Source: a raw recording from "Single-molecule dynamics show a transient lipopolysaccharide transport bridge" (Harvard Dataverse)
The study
The authors fluorescently label one subunit of the machine (LptA, B, C, D or E) at a time in bacteria, inferred to be live Escherichia coli, and film single molecules by TIRF, which lights only the cell side next to the coverslip. By general knowledge, these proteins carry LPS from the inner to the outer membrane.

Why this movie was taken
It is one of several recordings of cells treated with an inhibitor of LPS synthesis (LpxC), collected alongside untreated controls; treatment and subunit are inferred from file names, and compound, dose and duration are unknown. Grey is labelled LptB, the cytoplasmic ATPase of the inner-membrane complex; tag and dye are unknown. Cell outlines are not shown. Frames are 0.50 s apart, 0 to 74.8 s, the start of a 200 s recording; no stimulus occurs during it. The view is a spot-rich 30.7 µm square crop, 0.080 µm per pixel, smoothed, with static background subtracted and fixed contrast (brightest objects saturate), without bleach or drift correction. Spots can also vanish by bleaching, blinking or leaving the lit zone; some may be dye on the glass.

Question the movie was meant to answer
How long do LptB spots persist, and how do they move, when LPS synthesis is inhibited, compared with untreated cells?

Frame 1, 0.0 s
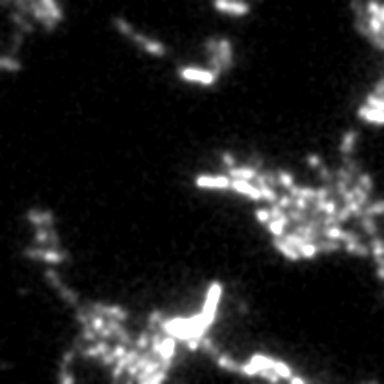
In these bacteria, LptB is the motor of the LPS export line. In E. coli, a pair of LptB subunits sits under the inner membrane, bound to LptF, LptG and LptC, and burns ATP to pull LPS out of that membrane. The LPS then moves along a periplasmic bridge of LptA to LptD and LptE, which place it on the cell surface. LpxC catalyses the first committed step of LPS synthesis, so the inhibitor should starve the line of cargo; in E. coli, blocking LpxC also leads to loss of LptA and LptD, as if the bridge falls apart [PMC8727689]. LptB motion can report indirectly on that bridge: a complex tethered to the nearly immobile outer membrane should stay put, whereas an unbridged one should diffuse in the inner membrane.

At the start, the cells carry abundant labelled LptB. Crowded groups of cells show many separate puncta over a hazier signal, probably single complexes or small groups above overlapping, out-of-focus or fast-moving molecules. A few rods about 2–3 µm long, the size of single E. coli cells, and a bent object joined to the lower group are so full of signal that individual molecules cannot be resolved. Other isolated cells and thin chains are dimmer than the crowded groups, so LptB signal does not follow isolation. The cell-to-cell difference could reflect LptB level, labelling, contact with the glass or, if an added dye was used, damaged cells taking up more. One frame cannot separate tethered from mobile LptB, or show the drug's effect.

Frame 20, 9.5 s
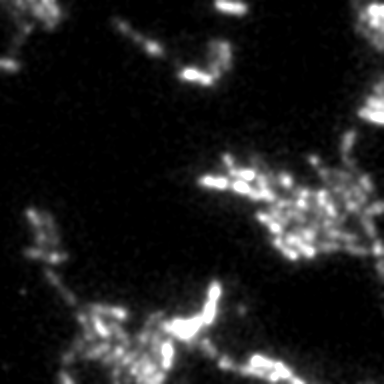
LptB keeps rearranging within cells that themselves stay put. Inside the large group, many puncta shift, merge or disappear between views 1.5–2 s apart, while the group keeps its outline. This suits inner-membrane complexes diffusing a few tenths of a micrometre in that time. Unbound LptB in the cytoplasm would probably move too fast to form such spots and may add to the haze. Not everything is mobile: bright spots along the group's left and lower edges recur near the same places for most of the 9.5 s, and a punctum inside the group holds from the first frame, though it dims and stretches after about 5 s. These could be bridged or confined complexes, but in such crowding one molecule may replace another.

The saturated rods only begin to dim, by a few per cent, and the narrow stem of the bent one starts to look beaded, exposing uneven LptB signal; bleaching probably explains this better than LptB loss. A faint off-cell spot, perhaps dye on the glass, fades and returns in place, so a vanishing punctum need not mean a complex left. Without untreated cells, this mobility cannot be credited to cargo starvation.

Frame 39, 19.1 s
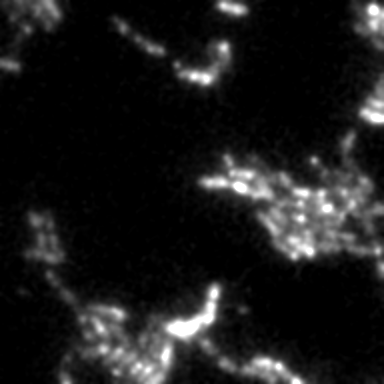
Some LptB now looks held in place while its neighbours rearrange. Inside the large group, one bright punctum, at a site occupied since the first frame, stays within about 0.3 µm of its place from 9.5 to 19.1 s, stretching around 12–13 s and tightening again by 18–19 s. A freely diffusing inner-membrane complex would probably wander farther, so this one may still be bridged to the outer membrane despite the inhibitor, perhaps using remaining LPS, or be otherwise confined or aggregated. Successive molecules at one site could also mimic a single long stay, and the stretching hints that more than one is there.

Other stays end sooner. A nearby punctum holds its place until 16.1 s and is much dimmer by 17.6 s, with no clear path leading away, which fits bleaching, blinking or release followed by fast diffusion. The group's left-edge puncta fade by 17.6 s, leaving a fainter line, while a lower-edge one remains. The bright rods dim further without losing their shape, so bleaching probably still shortens apparent LptB lifetimes, and these endings cannot be read directly as bridge breakage.

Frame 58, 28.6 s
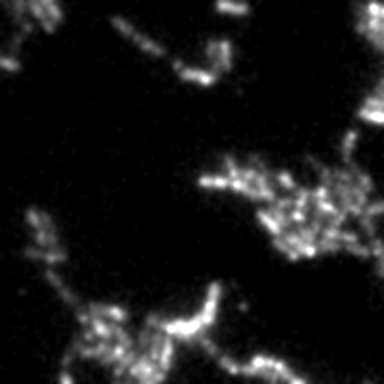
Some sites keep LptB for a long time, while others lose it and gain it again. The long-lived punctum inside the large group has now been occupied for the whole 28.6 s, but it is not rigid. It shrinks at 22–24 s, regains signal, and from 25.6 to 28.6 s stretches, its brightest part sliding about 0.35 µm to one side. Such a slide suits a second LptB molecule beside the held one better than one immobile complex. The lower-edge punctum also persists. Both fit LptB that is still bridged, confined or aggregated under the inhibitor.

Elsewhere, the bright punctum where the narrow arm joins the group fades between 20.6 and 22.1 s, and a compact spot stands out close to that place at 27.1–28.6 s. A mid-group punctum disappears and returns similarly, and the left edge, which had faded by 17.6 s, brightens again. New complexes diffusing in or dye blinking could each explain this, so one site's history need not be one molecule's dwell time. In the bent bright rod, a punctum near the tip that had stayed in place since it became resolvable is lost within half a second, at 24.1–24.6 s, a step that fits bleaching or release; the bright rods otherwise keep dimming gradually, as bleaching would predict.

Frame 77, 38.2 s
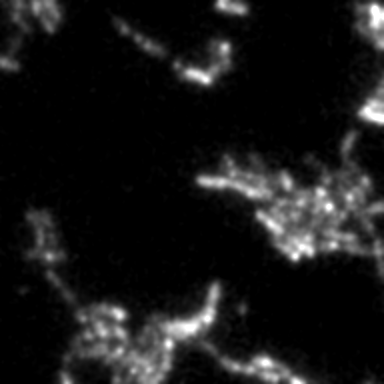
LptB stays differ widely from site to site, as expected if some complexes are held and others are free. The long-lived punctum inside the large group keeps its place, so that site has been occupied throughout the first 38 s, but it shrinks at 31–36 s and then brightens sharply at 36.6 s. Simple loss of labelled molecules cannot explain that; blinking or newly arriving LptB probably adds to it. Its mid-group neighbour is brightest until 31.6 s, drops within half a second, stays in place at the lower level until about 35 s and is gone by about 37.5 s, again with no visible exit path. Such a stepwise end fits a spot of several labelled molecules lost one after another.

The persistent lower-edge punctum fades after 35.1 s while a spot about 1.3 µm away brightens. That second site already carried signal, so this is probably not one complex hopping. Along the narrow arm, puncta shift by about half a micrometre and then give way to a smoother line, fitting mobile LptB. Lasting sites therefore survive under the inhibitor, but they do not prove intact bridges.

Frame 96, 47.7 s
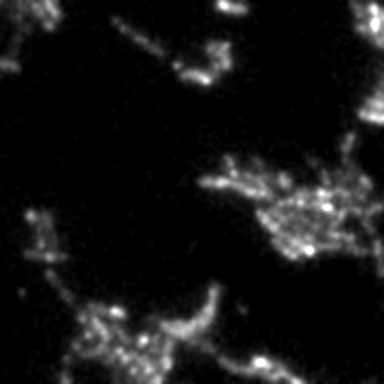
Several LptB sites in the large group now hold at once, while signal around them turns over. The long-lived punctum stays within about 0.2 µm of its place, bringing that site's occupancy to the full 48 s so far. A neighbour roughly 1.2 µm away stands out from 39.7 to 46.2 s, and both are weaker by 47.7 s. On the lower edge, the earlier site sharpens again by 41.2 s and remains bright and in place to the end. Such shared stillness fits bridged, confined or aggregated LptB. Because the bridge proteins LptA and LptD are reported to be lost when LPS synthesis is blocked [PMC8727689], stillness alone does not show that these complexes are still bridged.

Left-edge LptB is in between: a smooth line beads by 41.2 s and then gathers into a compact spot at 43.2–44.2 s, which blurs at 44.7 s, returns to the same place at 45.2–46.7 s and is gone by 48 s. A short hold with a blink or a brief escape would look like this. In the bent bright rod, the last clear punctum, near its bend, disappears between 47.2 and 47.7 s. A spot off the cells is seen only at 46.2 s, so brief dye-like signals on the glass probably add false short stays.

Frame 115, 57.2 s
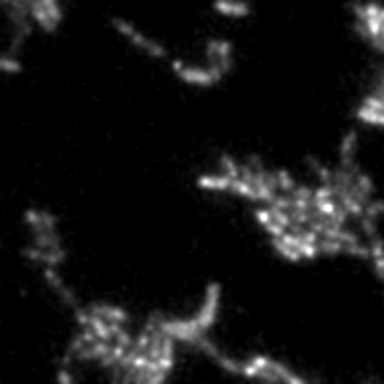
LptB keeps both behaviours side by side, with lasting sites and rapid turnover in the same group of cells, and even the longest-lived site now falters. Of two inner sites about 1.2 µm apart, the long-lived one dims and stretches from 50.2 s, is hard to tell from its surroundings at about 52–54 s, and is compact in the same place again by 54.7–55.2 s; the other is brightest at 49.2 s and then weakens. A return to the same spot fits a fixed site that loses and regains LptB, or dyes that blink. The lower-edge site has now held for about 16 s, but it dims from 54.2 s without moving. Loss of some labelled molecules from a multi-LptB spot, by bleaching or release, would explain that better than one complex departing.

The left edge does the reverse: a smooth line until 54.2 s, it brightens at 55.7 s and forms a compact spot by 57.2 s, so LptB was probably captured there or a dark dye recovered. Blinking is plausible, because a faint off-cell spot also goes dark and returns in place. In the neighbouring lower group, one bright punctum fades by about 56.5 s and another spreads into a line by 57.2 s, while new ones appear nearby, so short stays remain common under the inhibitor.

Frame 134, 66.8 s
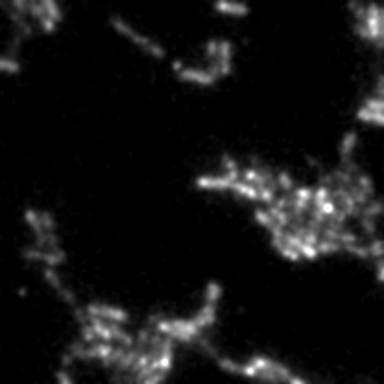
LptB goes on being held at some sites while it comes and goes at others. The inner site already occupied at 57.2 s stays bright and in place in every frame to 66.8 s, wandering by less than 0.1 µm. Beside it, two more sites sharpen, about 1.3 µm apart. The nearer is the neighbour that stood out at 39.7–46.2 s, now brightening again. The farther, about 2.1 µm from the inner site, appears within half a second at 59.2 s, weakens at 63.8–64.8 s and is back by 66.3 s; it too had held bright signal during the first 20 s. Signal returning to old places fits fixed sites that are refilled with LptB, though dark dyes recovering would look the same.

The left-edge gain was brief. Its compact spot spreads into a line by 60.2 s and is weak by 62.2 s, as expected for a loosely held or mobile complex. The lower-edge site nearly disappears into its surroundings at 58.7 s, then returns and peaks at 63.8 s, so my idea of lost labelled molecules does not suffice; blinking or replacement must contribute. Where the narrow arm meets the group, a new spot appears at about 61 s and is still in place at 66.8 s, while one above the arm fades by 62.8 s and returns by 65.8 s, so dwell times read from sites remain uncertain.

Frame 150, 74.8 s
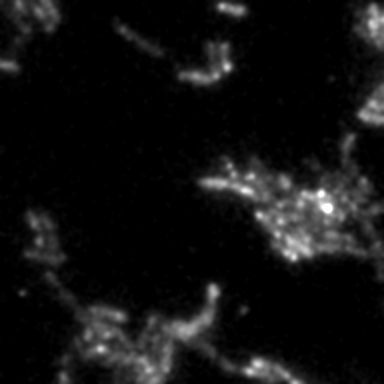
LptB is still held firmly at a few sites while most of its signal turns over. The brightest inner site remains occupied and in place in every frame, about 20 s since its last recovery, and it brightens and broadens from 73.3 s. Several labelled LptB may share that spot, with one arriving or a dark dye recovering. Such a lasting multi-LptB spot fits clustered bridges under the inhibitor, but an aggregate would look the same.

The two sites beside it have parted ways: the nearer persists, while the farther peaks at 68.3 s and sinks into the haze by 70.8 s without a visible exit path, flickering up again only briefly at 74.3 s. Its latest spell therefore lasts about 11 s. The spot at the base of the narrow arm ends more abruptly, between 68.3 and 68.8 s, after about 7 s in place. A punctum just inside the left edge stands out only at 68.3 s, as a briefly confined or blinking LptB would. The lower-edge site, bright for most of the movie, returns at 69.3 s and then empties, reaching its lowest level by 74.8 s. The thin chain of cells dims further too, so bleaching still shortens apparent stays, and only comparison with untreated cells can show whether the inhibitor changes them.

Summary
In E. coli, LptB burns ATP beneath the inner membrane so that its LptF–LptG–LptC partners can lift LPS toward the LptA bridge and LptD–LptE at the cell surface. LptB that is bridged to the outer membrane should stay put, while unbridged complexes should diffuse; an inner-membrane Tol protein does become slow when linked to outer-membrane proteins [PMC5852019]. Both patterns appear to coexist here, with LPS synthesis inhibited. One inner site in the large group holds LptB signal nearly throughout, from 0 to 74.8 s, mostly within 0.1–0.2 µm and never more than about 0.4 µm from its mean place. It fluctuates: it stretches at 25.6–28.6 s, brightens at 36.6 and 73.3 s, and almost sinks into its surroundings at 52–54 s, so several molecules, exchange or blinking probably contribute. A neighbour about 1.2 µm away stands out at 39.7–46.2 s and again from about 64 s. Elsewhere LptB turns over within seconds: a left-edge spot forms by 57.2 s and has weakened by 62.2 s, and a lower-edge site bright for most of the movie empties after 70 s. Signal over the cells falls by about 44% in 75 s, probably mostly by bleaching, since untreated recordings of the same dataset fall by about a third. No abrupt change in LptB behaviour common to all the cells is evident.

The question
The movie answers this partly. LptB sites stay occupied for anything from a second or two to tens of seconds. Other puncta shift by about half a micrometre or vanish, as along the narrow arm by 38.2 s. These are lifetimes of sites, not proven dwell times of molecules, because crowding, bleaching and blinking blur identity. Stillness is compatible with surviving bridges, but also with confinement or aggregation, and bridge proteins LptA and LptD are reported to be degraded when LpxC is blocked [PMC8727689]. Long and short stays also coexist in untreated cells. When bright points are linked from frame to frame in the same way, about 9% of those lasting at least 1 s last 10 s or more in two untreated recordings, against 12–16% in four treated ones (about 13% here). That gives no sign that the drug shortens stays at this frame rate, but it is not evidence that it lengthens them: in the treated recordings most of the contrast is the fixed outline of hazy cells, which mimics persistence, and the label density differs. Whether the inhibitor frees LptB therefore stays open, and no diffusion coefficient was measured.

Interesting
1. Signal returns to the same places. The left-edge site is bright at 0 s, a line at 19.1 s and a spot again at 57.2 s; a site about 2.1 µm from the long-lived one is bright until about 21 s, faint at 37–57 s and bright again from 59.2 s. An outer-membrane anchor such as LptD–LptE might recapture LptB. Confidence is low, since off-cell spots also go dark and return. Two-colour LptB/LptD imaging at sparse labelling, with a fixed-cell blinking control, would test it.

2. The inner site brightens late although the bright rods have dimmed. LptB arriving from an unbleached pool could explain this, implying that the site outlives its molecules. Confidence is low to moderate, because the site saturates the display. Photobleaching only that site, then watching for recovery in live and fixed cells, would separate exchange from blinking.

3. A few rods and one bent object start far brighter than the grouped cells, while other isolated cells are dimmer than the groups. The bright ones could contain more LptB or, if a dye was added, be damaged cells that take up more. I am sure of the difference but not its cause; a bright rod also occurs in an untreated recording, so the drug is not needed for it. A viability stain and an unlabelled-strain control would help.

